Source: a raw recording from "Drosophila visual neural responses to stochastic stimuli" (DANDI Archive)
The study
The authors image neurons of the motion-detection circuit in the optic lobe of living fruit flies viewing visual stimuli. They alter ion channel expression in single cell types to ask how the timing of excitatory and inhibitory inputs relates to the speed tuning of motion detection. The direction-selective T4 cells (light edges) receive excitation from Mi1 and Tm3 and inhibition from Mi4 and CT1.

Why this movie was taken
It is one of many recordings of Mi1, here from a female control fly with no manipulation listed (Mi1_GC6f); others have altered channel or receptor expression in Mi1. Mi1 neurons carry GCaMP6f (brighter when calcium rises). Single grey panel, two-photon fluorescence, 930 nm excitation. The clip is an excerpt (raw frames 1897-2676 of 10105), 4 raw frames averaged per movie frame, about 0.31 s apart, 0 to 59.69 s, assuming the stated 13 Hz (the series header says 3 Hz, taken as an error). Lightly smoothed, fixed contrast; apparently already motion-corrected, so black margins or jumps can occur. Horizontal stripes or uniform flicker are probably stray stimulus light. Scale, orientation and the stimulus shown during the clip are not recorded. The clip was not chosen for its content and may be uneventful.

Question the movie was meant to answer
Does the calcium signal of Mi1 neurons in a control fly change over time during a visual stimulus session, and if so where and how fast?

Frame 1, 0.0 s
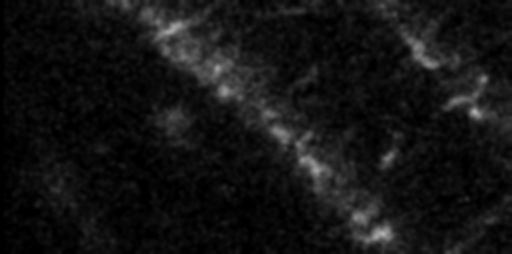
Mi1 is a columnar neuron of the fly medulla, with roughly one cell for each point in visual space. From other work, it receives input in layers M1 and M5 and has its output region in M9/10, and its calcium rises at light onset. Its main input, the lamina cell L1, releases glutamate and responds with the opposite sign, so light must lift an inhibition. That inhibition is spread over several synapses: Mi1 loses its light responses when the channel GluClα is missing everywhere, but not when it is missing from Mi1 alone, and the GABA receptor Rdl contributes too (PMC6845231). Mi1 then excites T4 dendrites in M10, and how that excitation is timed against inhibition from Mi4 and CT1 may help set T4's speed tuning. This control fly supplies the unmanipulated calcium time course, reported by GCaMP6f, which typically follows calcium within tenths of a second.

Here Mi1 arbors form one long band of neuropil, probably a single medulla layer cut across many columns, with brighter clumps strung along it that may be individual columns' terminals or varicosities. A second, sparser strand of branched processes runs roughly parallel, probably another Mi1 layer, and short fragments between the two could be connecting neurites crossing the optical plane. Resting signal is modest and uneven, but one frame cannot separate active terminals from those that hold more indicator or lie better in focus; later changes within the same arbors must decide.

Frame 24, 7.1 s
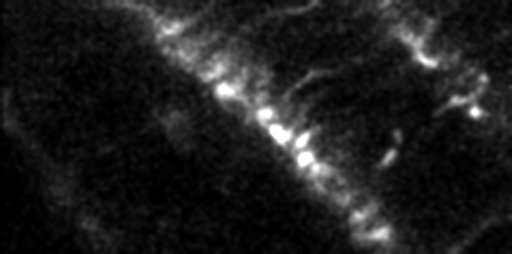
Mi1 columns gain calcium signal almost together, most steeply from the upper stretch of the band through its middle. Signal jumps everywhere at 0.3 s and sinks by 1.2 s. Upper-end columns lead near 3.1 s, mid-band terminals peak at 3.7 s, and both fade by 4.3 s. At 5.8 s the uppermost mid-band terminal and its neighbour just up the band step up by half or more, as stripes of stray stimulus light across the tissue weaken, which suggests that the stimulus changed then. All arbors drop by about a third to a half at 6.5 s and surge again, and at 7.1 s the mid-band and its upper neighbour reach their highest level so far. In that last rise most of the band, the parallel strand and the connecting neurite at least double from the trough, while the lower end gains only about 40%.

So broad a change fits a light increment shared by many columns, with drive or sensitivity differing between them; the unrecorded stimulus leaves this unproven. The inequality argues against a uniform gain shift, and the brightest clumps change most, so they are probably active terminals. Faint processes also come and go, so some focal movement is possible.

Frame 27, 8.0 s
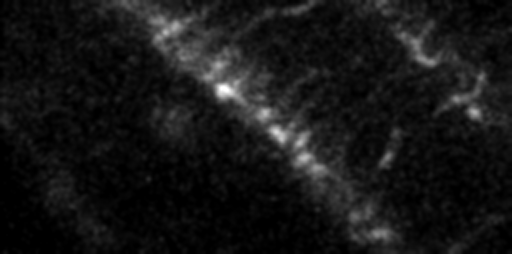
Mi1 arbors lose calcium signal across most of the field by 8.0 s, but not in a smooth decay. The band dims by 7.4 s, recovers most of it at 7.7 s, when the upper-end columns are brighter than at 7.1 s, and then everything drops together within 0.3 s. The loss is uneven: the lower end halves, the mid-band terminals that led at 7.1 s fall by about 40%, and the upper end by about 30%. The terminal just up the band from the mid-band group loses only a fifth and is now the strongest. That shift in balance fits calcium being cleared sooner from some columns than from others, probably as light dimmed over many columns but less over that neighbour's patch. GCaMP6f can decay this fast.

The parallel strand, connecting neurite and nearer rounded body follow the last drop, so the cause is shared well beyond the mid-band. Full-field darkening driving all columns could do this. Small axial movement of the brain could contribute, but the terminals keep their outlines at 8.0 s, so focus is not an obvious main cause.

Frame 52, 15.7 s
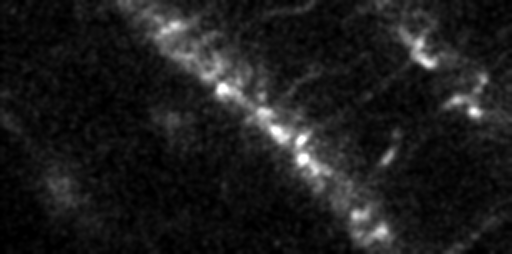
Mi1 activity swings together across the columns, then moves between groups of them. Signal dips at 8.3 s, recovers to a broad peak at 9.5 s and collapses everywhere at 10.2 s, in the parallel strand and connecting neurite as well as the band, so that fall was shared. Stripes of stray stimulus light then strengthen for about five seconds, and the pattern becomes more regional. Upper-end columns flare to their highest level so far at 11.7 s while mid-band terminals are only moderate, and have halved by 13.2 s. Mid-band terminals climb from about 13 s and lead at 14.5 s, when the upper end is dim. At 15.7 s the whole band surges by about half in one step, including both ends, as the stripes weaken again, about 10 s after the step at 5.8 s.

That repeat suggests that a cycling stimulus drives the surges. The slower handover between column groups could reflect different patches of visual space or different time courses after the stimulus changes.

Two diffuse, rounded bodies beside the band also brighten, the nearer from 10.8 s and the farther by 11.7 s. They may be Mi1 cell bodies, which would make the band a distal layer such as M1, but their identity is unproven.

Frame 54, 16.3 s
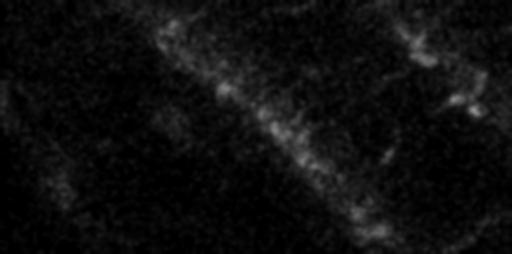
Calcium signal collapses across all the Mi1 arbors within 0.6 s, without passing to another group of columns. At 16.0 s the loss is still moderate, about a third at the lower end and less in the upper half. By 16.3 s the band has lost roughly 55-70% of its 15.7 s level and both clusters of the parallel strand about half. The connecting neurite dims too, and the two rounded bodies lose more than 40%, so the fall is shared by everything in view, though steeper in the band.

A shared darkening of the stimulus could do this: inhibition returns across many columns, calcium entry stops and calcium is pumped out. GCaMP6f can follow that quickly. The fall steepens after 16.0 s rather than slowing as a simple decay would, so the strongest darkening may have come then. Mid-band terminals also look softer at 16.3 s, which could be some movement in depth, or simply compact active terminals losing more signal than the diffuse neuropil around them. Movement in depth should bring some structures into focus as others leave it, yet none brightens here, so shared calcium loss is the better reading. A brief loss of overall gain cannot be excluded from this one step.

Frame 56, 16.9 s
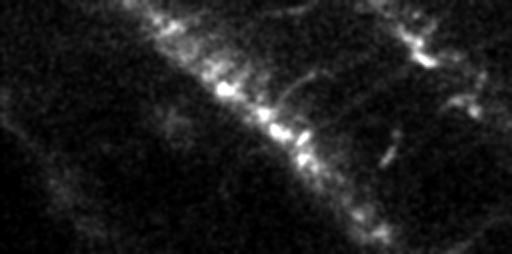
Mi1 arbors regain their calcium signal everywhere within 0.6 s. By 16.6 s the mid-band terminals and their upper neighbour have nearly doubled and are compact again, while both ends still lag. By 16.9 s the mid-band rises by a further half, the upper end more than doubles from dim and the lower end gains about a third. The parallel strand rises too, its upper cluster by about 60% and its lower one by about 30%, and the nearer rounded body brightens.

A light increment lifting inhibition from many columns would produce such a broad rise, with GCaMP6f following quickly enough, and the delay at the upper end suggests that its drive came slightly later or more weakly. The slanted terminal stands out more clearly at 16.6 s and the thin process beside the band becomes traceable by 16.9 s. That could mean tissue returning to focus, but active terminals brightening above diffuse neuropil would look the same. Every structure rises together, as every one fell together at 16.3 s, which fits shared drive at least as well as movement in depth.

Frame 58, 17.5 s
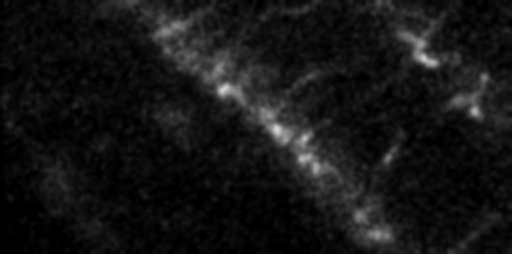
Mi1 terminals lose calcium signal again, in similar proportion along most of the band. Upper-end, mid-band and neighbouring terminals each drop by about a fifth to a quarter by 17.2 s and by a similar fraction of what remains by 17.5 s, leaving about 55-65% of the 16.9 s level. The lower end fades less, by about a fifth overall. In the parallel strand the upper cluster dims early and the lower one only slightly, so neither stray light nor one global gain change explains the whole pattern.

A roughly constant fractional loss per step is what calcium being pumped out and released from GCaMP6f would give, after a light decrement lets inhibition return over many columns. No column group clearly leads this fall. Most terminals stay recognisable, unlike at 16.3 s, although some soften as they dim, so a small depth movement could add to the loss.

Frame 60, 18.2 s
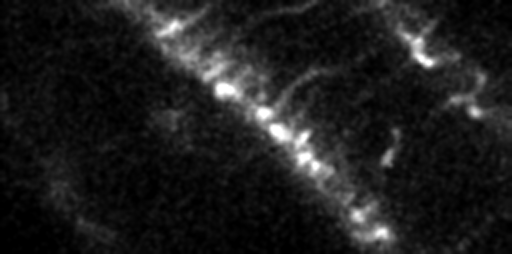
Mi1 terminals recover calcium signal along the whole band, in two steps that favour different regions. By 17.8 s the upper neighbour, the terminal at the upper edge of the mid-band group and the lower end each gain 40-50%, while the upper end does not recover. Between 17.8 and 18.2 s the upper end doubles, the mid-band terminals gain about half and the lower end nearly 40%. The connecting neurite rises strongly, the parallel strand's upper cluster by about a fifth and its lower one less, and the rounded bodies slightly, so a global gain change does not explain this.

Renewed calcium entry as a light increment lifts inhibition is the likely cause, reaching the upper-end columns last, as at 16.6-16.9 s. The thin process beside the band becomes traceable again as the terminals brighten, which could be refocusing or its own calcium.

Peaks near 15.7, 16.9 and 18.2 s suggest a rhythm of about 1.2 s, though three peaks sampled every 0.3 s are too few to establish one.

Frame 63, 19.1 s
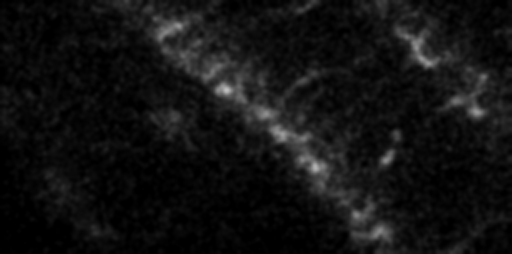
Mi1 terminals lose most of their calcium signal along the band, in two drops separated by a partial rebound. The first, by 18.5 s, is uneven: the upper end and the terminal beside the thin process lose 40%, while terminals just down the band lose only about a tenth. By 18.8 s that terminal, its upper neighbour and the upper end partly recover, but the lower mid-band, the lower end and the parallel strand do not. A rebound confined to part of the layer cannot be a global gain change, and probably reflects drive returning to those columns alone.

Everything then falls by 19.1 s: mid-band and upper-neighbour terminals by about 40-55%, the ends by about a third and the parallel strand and rounded bodies least. That is what calcium clearance would give as inhibition returns across the columns. The thin process stays traceable at 19.1 s, which argues against a large change of focus, although the slanted terminal softens and some movement may exaggerate the drop.

The 18.8 s rebound falls where a 1.2 s rhythm would place a trough, which weakens the case for regular cycling at that period.

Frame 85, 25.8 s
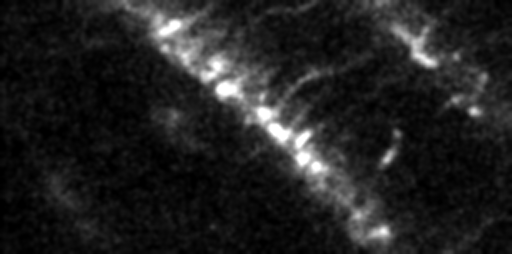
Mi1 columns along the band raise their calcium signal in a single step at 25.8 s, the clearest response so far. Before it, columns part company. The upper neighbour and the uppermost mid-band terminal stay high until 20.6 s, then fall by half at 20.9 s and remain mostly low for several seconds, as stripes of stray stimulus light strengthen. Terminals just below them instead recover from about 22.8 s and lead by 23.1-25.5 s. Between 25.5 and 25.8 s, as the stripes weaken, the upper end more than doubles, the upper neighbour and uppermost mid-band terminal nearly double, and the lower mid-band, already bright, gains less. Both strand clusters rise by about a third, the lower end by less, and the connecting neurite and rounded bodies by 70% or more.

The slanted terminal and thin process are well outlined before the step, so refocusing alone is a poor explanation, and the inequality argues against a global gain change. Comparable steps came at 5.8 and 15.7 s, so this is probably the onset of a stimulus repeating every 10 s, which lifts inhibition from many columns at once. The rounded bodies share the rise, so they remain plausible as Mi1 cell bodies.

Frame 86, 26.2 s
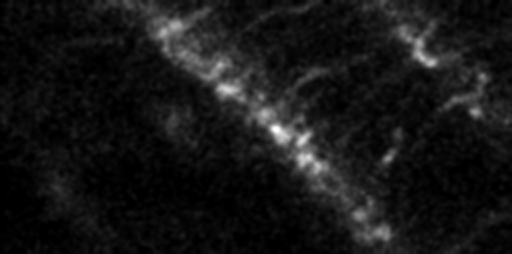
Mi1 terminals lose most of the calcium signal gained at 25.8 s within a single 0.3 s step. The upper end, the upper neighbour and the uppermost mid-band terminal fall by 40-50%. The next terminal down loses only a quarter, keeps a bright core and now leads. The lower end drops by about a third or more, both clusters of the parallel strand by 30%, and the rounded bodies by about as much, so the loss is shared by every structure but clearly unequal.

Probably the light increment at stimulus onset ended, inhibition returned and calcium was pumped out; losing under half the signal in 0.3 s is fast but possible for GCaMP6f. The slanted terminal and most mid-band terminals keep their outlines as they dim, which supports clearance. The upper columns, which had jumped most from a low level, lose most again, as a transient onset response would. The thin process retreats from the band and others emerge, so a little depth movement may contribute, but nothing brightens as it would if another depth had come into focus.

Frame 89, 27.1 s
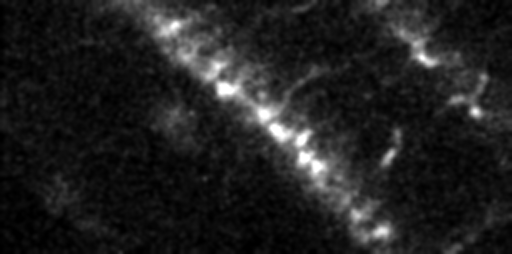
Mi1 arbors end this interval with the largest shared step so far, after first falling further. At 26.5 s the upper neighbour and uppermost mid-band terminal rebound by about a quarter, while the lower end keeps falling. By 26.8 s the whole band is dim and the slanted terminal has lost contrast. Within the next 0.3 s everything roughly doubles: the mid-band, the upper end and the lower end each rise by a factor of about 1.8 to 2.6. The connecting neurite, both clusters of the parallel strand and the rounded bodies rise by 65-90%.

Such a shared rise probably reflects a light increment reaching many columns together and lifting their inhibition, rather than a patch of light over one group. Terminals regain their outlines as they brighten, so movement in depth could add to it, but a shift in focus would not be expected to double both layers, the neurites and the rounded bodies at once. This peak follows the 25.8 s one by about 1.3 s, similar to the spacing of the peaks near 15.7, 16.9 and 18.2 s, so fluctuations on that scale recur without showing a fixed rhythm.

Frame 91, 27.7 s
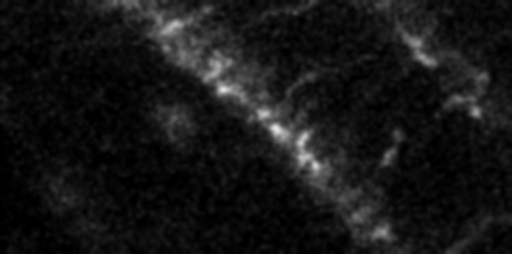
Mi1 terminals lose much of the calcium signal gained at 27.1 s, first in some regions and then in nearly all. By 27.4 s the lower end, the connecting neurite and the parallel strand have dimmed by about 20-30% and mid-band terminals only slightly around still-bright cores, while the upper end and the nearer rounded body go on rising. By 27.7 s the upper end falls by 40%, the mid-band and its upper neighbour by about a third, and the nearer rounded body with them. The display limit hides part of the brightest terminals, so the slow start in the mid-band may be partly apparent.

Calcium clearance is the likely cause: as light dims, inhibition returns, entry stops and calcium is pumped out. Because the upper end peaks one step later than the lower end, a wave of drive along the band or different column time courses could underlie the staggered fall, and one gain change could not. Mid-band terminals stay recognisable in place and the slanted one keeps its outline, so large defocus is unlikely.

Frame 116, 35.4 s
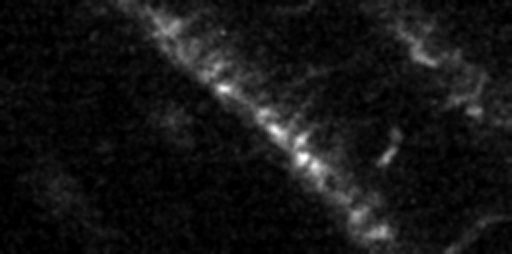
Mi1 activity changes character across this interval, from swings shared by all columns to slower shifts between groups. Upper-end and mid-band columns are bright at 28.9 s. All arbors then collapse together at 29.2 s, to the lowest shared level so far, and by 29.8 s they have surged back, the upper neighbour strongest. That neighbour keeps its lead until about 30.5 s, then falls as stripes of stray stimulus light return. At 31.4 s the band is dim although the parallel strand's lower cluster has gained, which argues against a global gain change. By 32.3 s both ends of the band, the strand's lower cluster and the farther rounded body flare while the mid-band stays moderate. By 33.5 s the mid-band leads and the upper end is fading; at 35.4 s the mid-band is still the brightest part.

The early collapse and surge fit a changing light level shared by many columns, and the later handover resembles that at 11.7-15.7 s. Columns may see different patches of visual space, or recover at different rates after the stimulus. The thin process reaches the band at 34.2 s while terminals are dim and is faint at 35.4 s when they are bright, so it is a poor guide to terminal focus.

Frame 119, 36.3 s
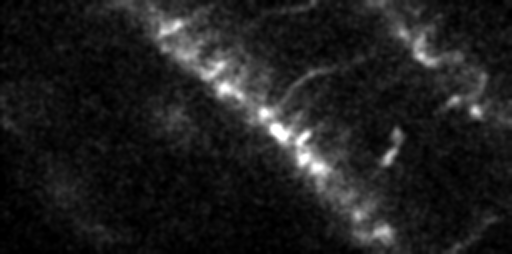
Mi1 arbors dip and then surge together, in proportions that are similar along the band. Signal falls in most structures by 35.7 s. In one step to 36.0 s the mid-band terminals rise by about 75% or more, the upper neighbour nearly doubles and both ends gain 70-80%. Both clusters of the parallel strand and the connecting neurite rise by 60-90%, and the rounded bodies by less. Over the next 0.3 s the upper neighbour and the slanted terminal ease back while the upper end still climbs.

This step comes about 10 s after the one at 25.8 s, as stripes of stray stimulus light weaken, so it is probably another stimulus onset lifting inhibition from columns across the layer. The slanted terminal keeps a sharp outline at 35.7 s while dim, then doubles in brightness, which supports calcium entry over refocusing. The upper end's later rise could reflect a later increment there. The thin process sharpens as the band brightens, so some depth movement remains possible, but every structure rises together.

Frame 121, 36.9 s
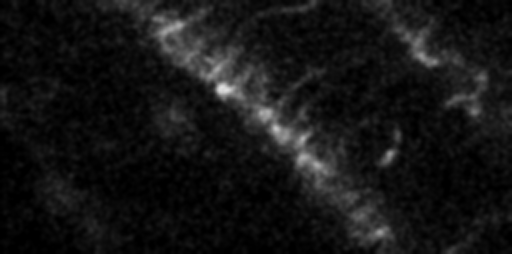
Mi1 terminals lose their surge of calcium signal, slightly and then steeply, and the upper neighbour outlasts the rest. By 36.6 s most structures have eased by about 5-15% and stay compact, while that neighbour, just up the band from the mid-band group, gains a little. By 36.9 s the mid-band and lower end have fallen by about 40%, the parallel strand's lower cluster by half, and the upper end and the neighbour by only about a fifth, so the neighbour now leads. The nearer rounded body also drops by a fifth. The unequal fall argues against a global gain change.

Light probably dimmed over many columns, so that inhibition returned and calcium was pumped out, but less completely over the neighbour's patch. The brightest mid-band terminals were near the display limit, which may hide part of the first decline. Some terminals soften at 36.9 s, yet the slanted one keeps its outline, so defocus is not needed to explain the loss. The thin process fades before the steep drop and partly returns during it, again making it a poor guide to terminal focus.

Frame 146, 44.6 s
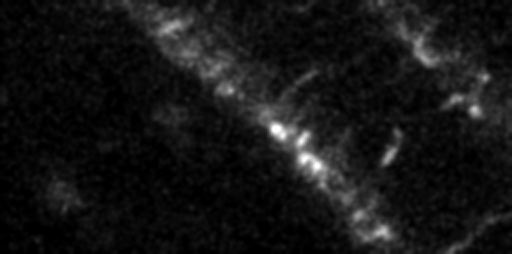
Neighbouring Mi1 columns separate their activity: the terminal just up the band from the mid-band group loses its lead while the mid-band terminals surge without it. That neighbour leads through 40.6 s despite brief dips, including one at 38.2 s when the whole band is dim. It then falls by more than half by 41.5 s, as stripes of stray stimulus light return, and stays weak to 44.6 s. The upper end flares at 42.5 s with several mid-band terminals bright. After a shared low at 43.4 s, the mid-band terminals nearly double in one step at 43.7 s and hold that level to 44.6 s, while the upper end and the neighbour stay dim.

The slanted terminal is similarly compact at 39.4 and 44.6 s, so a simple refocus poorly explains the neighbour's loss. The neighbour also lost its high level near 10.2, 20.9 and 31.0 s, so its column seems to follow a stimulus that cycles about every 10 s. The mid-band and upper-end columns respond at other times in the cycle, probably because they view other patches of visual space or recover differently between presentations.

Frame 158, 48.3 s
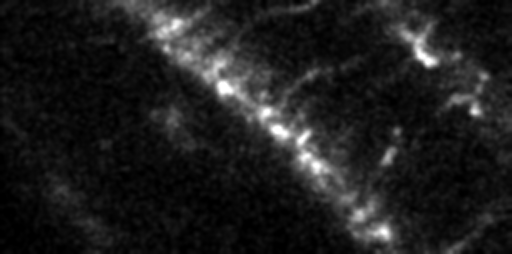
Mi1 columns that had separated now rejoin in a single step: between 45.5 and 45.8 s the weak upper neighbour and the upper end more than double and the already bright mid-band terminals gain about a third or more. The parallel strand gains only 10-20%, so a global gain change cannot explain this. Much of the rise is gone by 46.2 s, when the lower end halves. The neighbour and mid-band then recover by 46.5-46.8 s, but the lower end does not. All arbors collapse by 47.4 s, the deepest trough here, and start to recover at 47.7 s. A second surge by 48.3 s includes the lower end and both clusters of the strand, the upper one more.

The 45.8 s step comes about 10 s after the one at 36.0 s, as stripes of stray stimulus light weaken again, so it is probably a stimulus onset lifting inhibition from many columns. The rapid losses and gains that follow fit a light level that keeps changing, with the lower-end columns driven differently. Terminals stay identifiable through most of these swings, which favours calcium over simple refocusing, although the lower end blurs in the 47.4 s trough, so some depth movement may deepen it.

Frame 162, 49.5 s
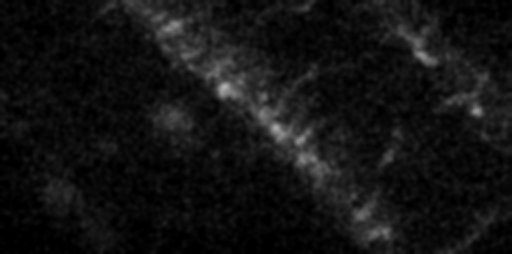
Mi1 terminals along the band lose their calcium signal twice, with a rebound between. By 48.6 s the mid-band terminals, the slanted one and their upper neighbour have dimmed by about a third while the lower end falls little. By 48.9 s they are bright and compact again, although the parallel strand keeps fading, so the rebound is not a global gain change. The surge persists at 49.2 s, then everything falls by 49.5 s: the band by about half, the connecting neurite and the strand's upper cluster by about 40%, and the strand's lower cluster and the rounded bodies by only about a fifth.

Light probably dimmed over many columns, letting inhibition return and calcium be pumped out. The slanted terminal keeps its outline while dim at 49.5 s, which supports clearance, and the unequal fall makes a simple loss of gain unlikely. Others soften, and a second thin process is seen beside the band only at 48.9 s, so depth may also shift a little.

Troughs at 47.4, 48.6 and 49.5 s are not evenly spaced, so these rapid swings follow no clear rhythm.

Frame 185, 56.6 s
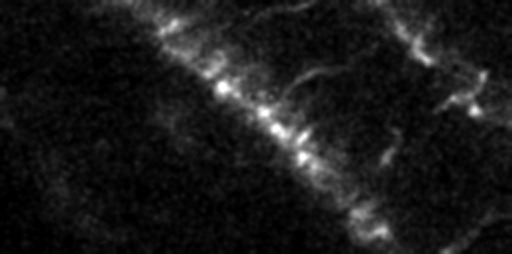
Mi1 activity passes from the upper neighbour to the lower end of the band, and then to its middle. The neighbour stays bright in bursts to 50.5 s and is dim by 51.1 s, as stripes of stray stimulus light return. The lower-end terminals flare by 52.0-52.3 s while the mid-band is dim, and stay fairly bright through 54.2 s as upper-end columns join them. Mid-band terminals climb slowly to 55.4 s, and almost the whole field dims by 56.0 s. Then, in one step to 56.3 s, the mid-band and its upper neighbour nearly double, the lower end gains half or more, and the upper end and parallel strand about a third; most of this persists at 56.6 s.

The step follows that at 45.8 s by about 10 s, again as the stripes weaken, so it is probably a stimulus onset lifting inhibition from many columns, strongest in the mid-band. The slower handover before it resembles those after 10.8 and 30.8 s. The slanted terminal is crisp at 55.4 s and brighter at 56.6 s, which favours calcium entry over refocusing. The nearer rounded body fades between 51 and 56 s, as it faded at 12-15 and 21-24 s, so this belongs to the slow cycle more probably than to a steady drift in depth.

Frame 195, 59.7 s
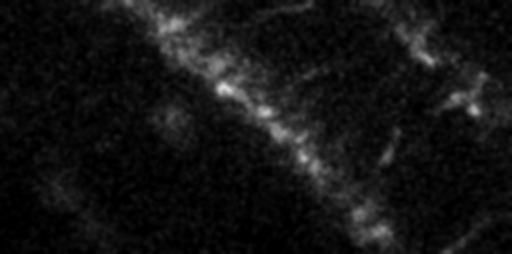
Mi1 terminals in mid-band lose the surge of 56.6 s by 57.2 s and never fully restore it, whereas their upper neighbour does. The lower end dips with them only briefly and is brighter than before at 57.5 s, again separating it from the mid-band. At 58.5 s the neighbour matches its 56.6 s level while the mid-band stays moderate, and at 59.4 s it is still strong as the mid-band and lower end fade. By 59.7 s all have dimmed, the neighbour least, so it leads again; its late hold within the response repeats that of earlier cycles.

Probably inhibition returned to these columns at different times as light changed over them. The slanted terminal stays recognisable at 57.2 s, supporting calcium clearance; its softer outline by 59.7 s leaves a little movement possible. The nearer rounded body brightens toward the end, as it did late in earlier responses.

Across the clip, this control fly's Mi1 signal changes on two scales: a cycle of about 10 s in which column groups peak at different times, and shared swings within about 0.3-1.2 s that are largest during half of each cycle. The cycle makes a visual cause likely, but without the stimulus record neither that nor calcium's exact share is settled.

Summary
Mi1 neurons carry light-increment signals through the medulla columns to T4. From other work, light lifts an inhibition of Mi1 that depends on glutamate, GluClα and GABA receptors at several synapses (PMC6845231); Mi1 depolarises, calcium rises and acetylcholine is released. Here GCaMP6f reports calcium in a band of Mi1 arbors, probably one layer cut across many columns, and in a parallel strand that may be another layer.

The signal follows a cycle of about 10 s. Near 5.8, 15.7, 25.8, 36.0, 45.8 and 56.3 s, band terminals step up, usually with nearly everything else. About five seconds of rapid surges and collapses follow, as at 16.3, 29.2 and 47.4 s. In the other half, swings are about half as large and activity moves between column groups: the upper end at 11.7, 32.3 and 42.5 s, the lower end at 32.3 and 52.0 s, the mid-band at 14.5, 33.5 and 44.6 s. Stripes of stray stimulus light also wax and wane every 10 s, weakest during the rapid half, so the stimulus probably sets the cycle. Depth movement may add to some changes.

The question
Yes. The Mi1 signal changes throughout, on two scales. The terminal just up the band from the mid-band group is about 30-60% brighter in the rapid half of each cycle than in the other, and its uppermost mid-band neighbour follows it; other groups peak at other phases. Fast changes take 0.3-1.2 s, close to the sampling limit, and often halve or double the signal. They are shared by both layers, connecting neurites and rounded bodies, but are about twice as strong in the band as in the strand's lower cluster. The stimulus itself is not recorded, so which light change causes which response is unproven, and clipping of the brightest terminals makes peak amplitudes minimum values.

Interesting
First, neighbouring columns follow the same cycle at different phases: the upper neighbour holds its level late into each response, while mid-band terminals rise before it and the ends flare afterwards. Separate receptive fields, or different recovery after the stimulus, could do this. I am confident of the phases, less of the cause. Mapping each terminal with small flashes would test it.

Second, the fast swings are nearly twice as large in the half of each cycle that probably holds the stimulus, with no matching rise in sideways movement. Shared visual drive fits best, but movement in depth or a stimulus-linked gain change could contribute. Confidence is moderate. A calcium-insensitive red marker imaged with the stimulus record would decide.

Third, the strand's lower cluster changes only about half as much as the band. Mi1 might regulate calcium separately in each layer, but the strand may belong to other columns, so confidence is low. Sparse labelling and volumetric imaging of single Mi1 cells would decide. Removing GluClα from Mi1 alone would be a weak test of the inhibition, because Mi1 keeps its light responses without it (PMC6845231).

